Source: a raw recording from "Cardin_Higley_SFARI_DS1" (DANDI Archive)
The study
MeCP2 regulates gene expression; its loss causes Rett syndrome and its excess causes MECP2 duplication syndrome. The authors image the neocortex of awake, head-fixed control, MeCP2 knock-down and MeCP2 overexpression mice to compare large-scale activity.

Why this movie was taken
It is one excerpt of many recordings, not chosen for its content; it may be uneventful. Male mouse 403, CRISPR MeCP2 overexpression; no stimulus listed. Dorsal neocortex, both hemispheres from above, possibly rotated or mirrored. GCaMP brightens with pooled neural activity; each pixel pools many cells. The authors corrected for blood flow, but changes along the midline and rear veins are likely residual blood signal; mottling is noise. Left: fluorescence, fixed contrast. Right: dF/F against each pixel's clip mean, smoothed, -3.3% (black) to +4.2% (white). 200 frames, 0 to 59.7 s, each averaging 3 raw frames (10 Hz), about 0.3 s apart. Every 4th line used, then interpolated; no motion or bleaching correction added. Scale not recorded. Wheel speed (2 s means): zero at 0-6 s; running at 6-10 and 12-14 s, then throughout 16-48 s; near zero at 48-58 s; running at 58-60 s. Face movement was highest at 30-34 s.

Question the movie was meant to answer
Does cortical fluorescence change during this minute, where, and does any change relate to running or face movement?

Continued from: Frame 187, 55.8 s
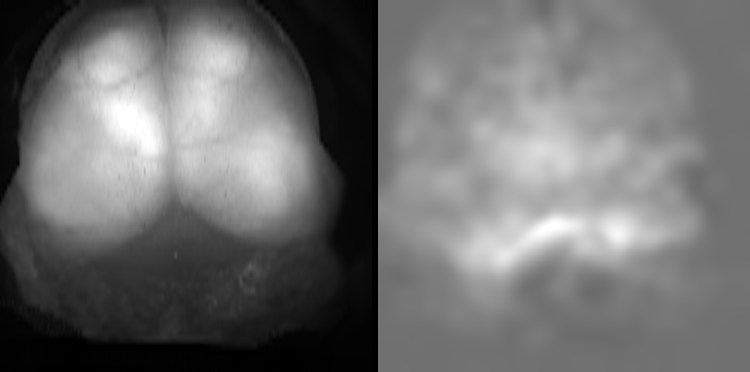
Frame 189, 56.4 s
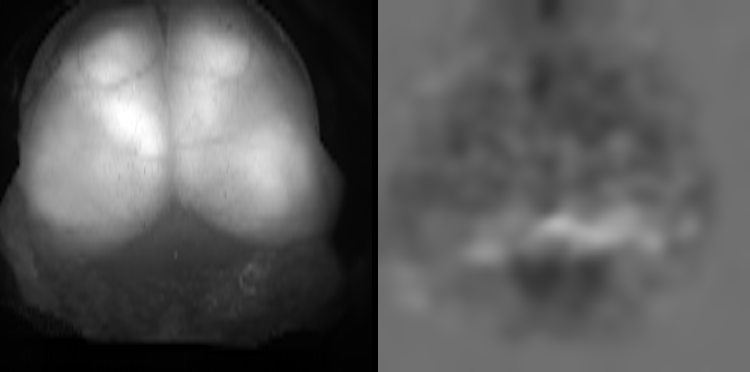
The broad resting activation is brief: within 0.6 s the cortex falls from above its one-minute average to below it. By 56.1 s both hemispheres are already near average, with only patchy elevation left in frontolateral and posteromedial areas. By 56.4 s frontal and central cortex, probably motor and limb somatosensory areas, are lowest on both sides. A short, shared volley followed by less firing and calcium clearance could produce this. With the wheel still nearly motionless, a passing arousal fluctuation or small body movement now seems likelier than sustained preparation to run, as with the rise at 4.8 s.

The rear sinus dims but stays bright as cortex drops below average, so the two do not simply follow one signal. However, the frontal midline and the tissue just behind the sinus darken along with cortex. The bright sinus border beside that dark tissue suggests slight brain movement or altered venous blood, which may exaggerate the fall.

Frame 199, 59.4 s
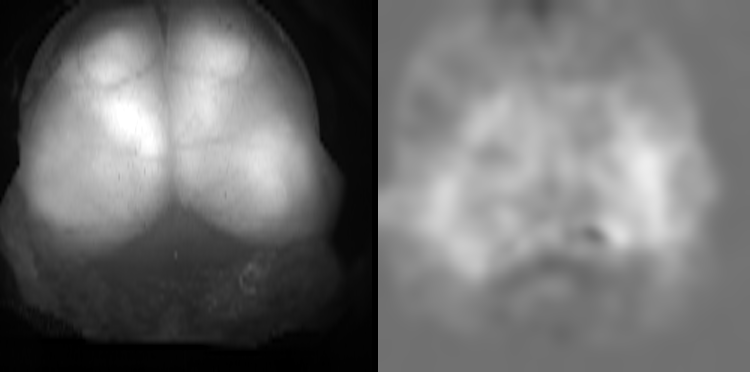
The cortex drops into one of its deepest lows of the minute, then swings to broad activation around the start of a new running bout. Activity sinks in both hemispheres from 57.0 s to a trough at 57.9 s, nearly regains average by 58.5 s, and exceeds it by 58.8 s. By 59.4 s most dorsal cortex is active, strongest in paired lateral to posterolateral bands, probably somatosensory, visual and association areas, with frontal cortex weaker.

The wheel averages show running from 58 s, so arousal drive, body sensation and altered visual gain could produce this surge. Earlier bouts also began near a low followed by a rise, making onset the most consistent link with running here, though 2 s bins cannot show which leads.

The midline and sinus blacken with cortex at 57.9 s, so blood or motion probably deepens the trough. At 58.8 s the sinus is still dark while cortex is bright, so the rise does not simply mirror it, although brightness reaching past one lateral margin suggests some motion.

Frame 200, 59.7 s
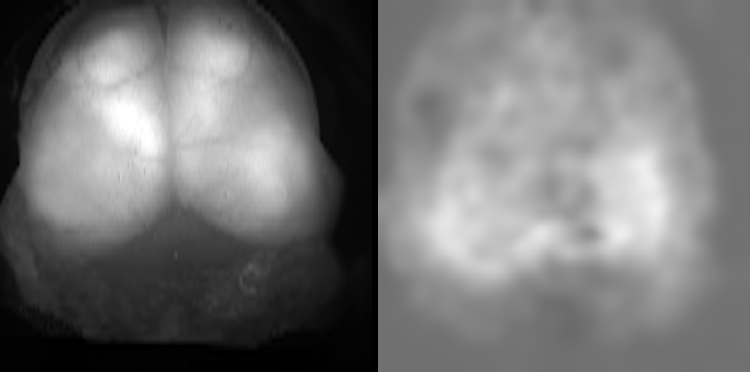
The running-onset activation concentrates in posterior cortex as the recording ends. Over 0.3 s, the lateral bands of 59.4 s broaden into two strong posterolateral areas, about 2.5-3% above average, probably visual and neighbouring association cortex, stronger in one hemisphere. Frontal cortex stays about 1% above average, and the medial zone between the foci changes little. Locomotion-linked arousal and altered visual gain could recruit these areas, as could visual motion, and the paired pattern resembles the burst at 7.2 s.

The brightness beyond the lateral margin fades while posterior cortex strengthens, and the tissue stays in register, which makes motion an unlikely source of the foci. The dark sinus band also lightens and a bright strip appears along the adjoining cortical margin, so the most posteromedial rise may be venous.

Across this minute, cortex averages about 0.4% above its mean in running bins and 0.7% below it at rest, and surges ride on that difference. Among running bins the level hardly follows speed, which fits a state signal; in other mice, cholinergic axons in visual cortex report locomotion in that binary way (PMC11281783). The frontal midline changes even more, so part of the difference may be blood. Frontal cortex also tends to be higher when the face moves more. The clip ends before showing whether this surge lasts, and one mouse cannot reveal an effect of MeCP2.

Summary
In the awake mouse's dorsal cortex, firing lets calcium into neurons and GCaMP brightens; as firing falls, calcium is cleared and the signal drops. Pooled activity was lower at rest (about 0.7% below the one-minute average) than in running bins (about 0.4% above), with surges of roughly 0.3-1.5 s at half height on top. At rest it began low (0.0 s), rose briefly at 4.8 s and fell by 5.4 s. Paired posterolateral, probably visual, areas surged at 7.2 s, around running onset; a broader surge followed at 9.0 s and the largest at 13.5 s. A one-sided posterior remnant lasted to 14.7 s. The long bout began with frontal and central activation at 17.1 s, spreading by 17.7 s. Further surges came mid-run at 31.8, 36.9 and 38.7 s; the first collapsed into a deep central and posterior low at 33.0 s. Activity fell as running stopped (49.2 s), surged at rest (55.8 s), reached a trough at 57.9 s and ended in strong posterior activation (59.7 s). Arousal, movement and sensory input probably shaped these swings. Rapid reversals along the midline and rear veins show residual blood signal; sideways brain movement was too small to explain them.

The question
The movie answers largely yes for change and running, with a blood caveat. Cortical fluorescence clearly changes, broadly (13.5, 31.8, 55.8 s) and regionally (7.2, 59.7 s). Its 2 s averages follow the wheel (r about 0.66), rises occurred around all four running onsets, and lows spanned pauses. Yet speed within running hardly mattered, and surges at rest (4.8, 55.8 s) and lows during running (33.0, 46.8 s) show that running does not set each moment's level. Cortex also follows face movement (r about 0.6), partly because both rise with running; with running accounted for, the face link is clearest in frontal cortex. The broad surge at 31.5-31.8 s came as face movement peaked, but cortex was low at 15.9 s and 33.0 s despite much face movement. The frontal midline follows running as strongly as cortex, and little of the wheel link is left once it is accounted for, so blood could supply much of it. Two-second averages cannot show which leads. A control mouse's clip shows a similar link with the wheel, so nothing here can be attributed to MeCP2.

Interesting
First, running seems to act as a state: cortex stayed above its resting level during 20-48 s of continuous running, regardless of speed. In other mice, cholinergic axons in visual cortex give such a binary locomotion signal (PMC11281783). Confidence is low to moderate, because midline blood signal tracks running too; calcium-insensitive fluorescence during running would test it.

Second, onsets recruited different areas: posterolateral first at 7.2 s, frontal and central first at 17.1 s. Arousal, visual input or body movement before each bout may select the pattern. Confidence is low to moderate; repeating onsets in darkness, with body video and retinotopic mapping, would separate these.

Third, at the face-movement peak a cortex-wide surge (31.8 s) drained from posterior and central areas first, leaving frontal and anterolateral cortex high at 32.4 s before most cortex sank at 33.0 s. Orofacial drive could outlast a shared arousal pulse there. Confidence is low, because this was one event and the rear sinus changed strongly nearby. Regressing many facial movements against signals with better blood correction would test it.

